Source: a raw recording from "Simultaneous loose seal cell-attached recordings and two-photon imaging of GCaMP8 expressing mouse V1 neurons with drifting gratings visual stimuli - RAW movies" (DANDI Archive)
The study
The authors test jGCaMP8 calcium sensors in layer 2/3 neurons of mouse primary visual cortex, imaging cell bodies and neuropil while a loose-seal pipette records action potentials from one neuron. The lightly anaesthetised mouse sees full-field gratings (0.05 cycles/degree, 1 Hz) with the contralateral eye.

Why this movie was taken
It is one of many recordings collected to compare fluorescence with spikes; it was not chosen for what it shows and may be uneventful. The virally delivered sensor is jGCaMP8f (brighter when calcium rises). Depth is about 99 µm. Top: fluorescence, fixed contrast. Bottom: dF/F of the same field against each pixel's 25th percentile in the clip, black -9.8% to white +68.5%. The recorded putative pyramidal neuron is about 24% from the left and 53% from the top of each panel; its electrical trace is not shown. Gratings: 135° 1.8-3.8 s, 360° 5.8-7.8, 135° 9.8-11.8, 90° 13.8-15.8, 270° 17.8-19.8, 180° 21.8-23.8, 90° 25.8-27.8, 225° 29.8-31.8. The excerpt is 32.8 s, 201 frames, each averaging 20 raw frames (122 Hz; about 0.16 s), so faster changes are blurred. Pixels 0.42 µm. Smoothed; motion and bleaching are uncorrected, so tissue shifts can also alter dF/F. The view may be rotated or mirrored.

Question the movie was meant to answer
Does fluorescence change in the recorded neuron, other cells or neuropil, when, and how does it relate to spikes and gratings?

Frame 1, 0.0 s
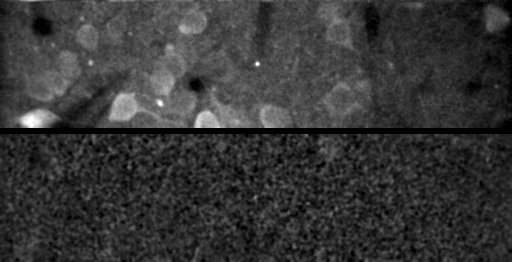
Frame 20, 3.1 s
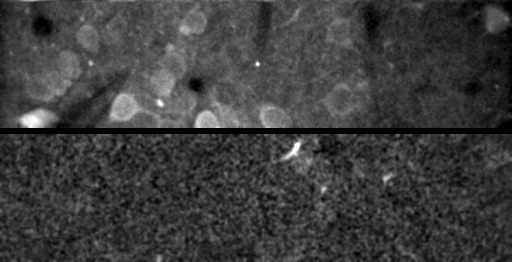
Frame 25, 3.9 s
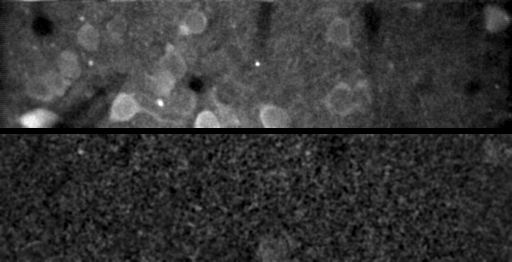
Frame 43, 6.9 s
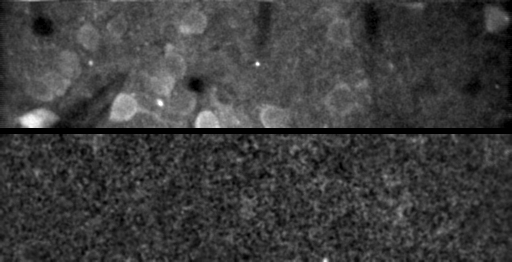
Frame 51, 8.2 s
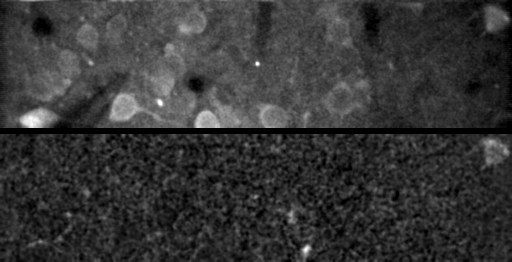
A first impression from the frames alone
Upper-edge soma is active mainly in the blanks and dims during several gratings, like a suppressed-by-contrast cell. The notes call each rise spontaneous, but they form a pattern. dF/F at this soma is raised faintly at 0.0 s and more clearly at 5.1-5.6, 17.7, 24.8-25.3, 28.5-29.5 and 32.0-32.8 s, nearly all between gratings. The same patch is darker than its surroundings at 2.8-3.1, 14.9-15.1 and 22.8-23.3 s, all during gratings. Exceptions are rises at 26.2-27.1 and 31.7 s during gratings, and dark patches at 3.9 and 12.3 s just after offset. Suppressed-by-contrast responses are known in mouse visual cortex, including in some VIP interneurons. Calling this cell one is inference. Refocusing is a serious rival, because other soma outlines sharpen in some of the dark frames.

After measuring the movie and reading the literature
Edge cell's preference for blanks is not established
A nerve cell at the picture's edge really lights up several times, but in both grey-screen and grating periods, and 33 seconds are too few to show that gratings quiet it; its dark look in some gratings is partly the surrounding tissue brightening and partly a small unexplained drop.

What could not be tested comes first. No other movie of this field was available, the cell has no electrical trace or type label, there was no contrast series, and depth shift was not measured. The tests of blank preference that do not rely on the clip's last second came out against the claim.

The cell is a blurred soma cut by the top edge. Its flashes are real: 8 peaks, 5 in blanks and 3 in gratings, mostly 10 to 41% against noise near 2%. Difference images confine the large rises to this soma and a few small spots, while 13 quiet somata barely change. That speaks against refocusing as their source, although slow drift does correlate with brightness.

Is activity mainly in the blanks? Over the whole clip blanks are 5.4% brighter (p=0.025), but the clip ends inside the largest rise. Without the last second p=0.29, and over whole cycles p=0.32. Five of 8 peaks in blanks is what chance gives (p=0.39). Across six movies, 4 of 72 active patches pass the same test, also about chance. The excerpt's end point alone is enough to produce the apparent preference.

Does it dim? The surround brightens by about 8% in the dark frames, which makes the patch look darker by contrast. That is not the whole account. In two gratings the cell falls 5.1% after neuropil correction, and 0.8% without it, relative to nearby blanks, lower than 13 of 13 quiet somata. This goes against a purely background explanation. Those two windows had been chosen because they looked dark, however, and with another set of reference blanks the uncorrected drop disappears. Across all gratings, with the rises left out, the deficit is 2.2% and p=0.24, though positive in 5 of 6 testable cycles. A small drop could reflect less firing, focus, or imperfect correction; the movie cannot separate them.

I favour spontaneous bouts not reliably tied to gratings (about 70%, inferred), with grating suppression at about 15%. The nearest work opened is PMC7591255, where labelled VIP cells fall below baseline at high contrast; PMC5519560 describes reliable neuropil responses under light anaesthesia. Nothing is left as new. The source passages read do not mention this cell.

A lead only: 2 of 4 small spots flash in time with the soma, but they were selected from its blank events. The unshown remainder of this recording and the other movies of this cell would decide the matter.

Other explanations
1. Suppressed-by-contrast or otherwise grating-suppressed cell. For: the dark-grating deficit above, 13 of 13; 7 of 8 cycles positive with correction; target slope on neuropil -0.36 against about +0.82 in quiet somata. Against: 3 of 8 peaks in gratings; p about 0.3 without the last second; event-free p=0.24; no contrast series or cell label. About 15%.
2. Offset or rebound response. For: rises 0.3-1.4 s after 4 of 8 offsets (3.8, 23.8, 27.8, 31.8 s). Against: none comparable after the other 4; the last began before offset. About 5%.
3. Refocusing or drift. For: y shift correlates 0.60 with the soma/surround ratio; locally 0.62; regression on structure components and shifts cuts the blank excess from 6.8 to 0.5%. Those components include neuropil activity, so that is no clean focus test. Against, for the rises: 13 quiet somata barely move; in-plane shift explains about 1 grey of 65-121. There is no z measurement, so it could contribute to the small dips and slow baseline. About 5% for the rises.
4. Network event shared with nearby processes. For: 2 of 4 small spots covary with the soma (r=0.56, p=0.01; r=0.41, p=0.005), and all the detected peaks of the four spots fall in blanks. Against: spots were chosen from blank-event difference images, so this is circular. About 5%.

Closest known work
Nearest: PMC7591255 (opened). VIP neurons in mouse V1 are suppressed below baseline by high-contrast gratings; suppressed-by-contrast cells are long reported at 1-5%. Same: the expected sign. Different: labelled cells, many trials, contrast series, running and stationary periods; here 1 unlabelled cell, 8 gratings, light anaesthesia, no established preference. Nothing is left as new.
PMC5519560 (opened): in mouse V1 L2/3, neuropil responds to gratings more reliably than somata and contaminates them (about 0.6), with stronger neuropil responses under light anaesthesia. Same: helps explain a soma looking dark against its surround. Different: other indicators, population statistics.
PMC5823956 (abstract only): neuropil contamination of ROIs.
PMC10060165 (opened in passages): source; r_neu about 0.8.

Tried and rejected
Registration: registered and static traces agree at r=0.997. Neuropil factors 0-0.9: excess persists, 3.3-5.7%. Truncation: significance lost. Quiet-soma neuropil slope 0.82 +/- 0.16, supporting a 0.8 factor. Structure-component regression: removes the difference but is confounded with neuropil. Event-free test: p=0.24; event frames were defined from the same trace, and its 13 quiet somata include 0 with a deficit as large. My first version said the dimming was mainly background; the comparison with quiet somata went against that and I have narrowed it. Processing: 20-frame averaging, smoothing and 8-bit display cannot create rises confined to one soma but blur onsets and make small percentages approximate. The 25th-percentile baseline sets what looks dark in dF/F; I measured brightness from the upper panel with display gamma undone. The excerpt (4020 of 19520 raw frames) ends inside the largest rise, and that alone makes the blank preference pass p<0.05. A check stopped on a script error; its tests were rerun in a check.

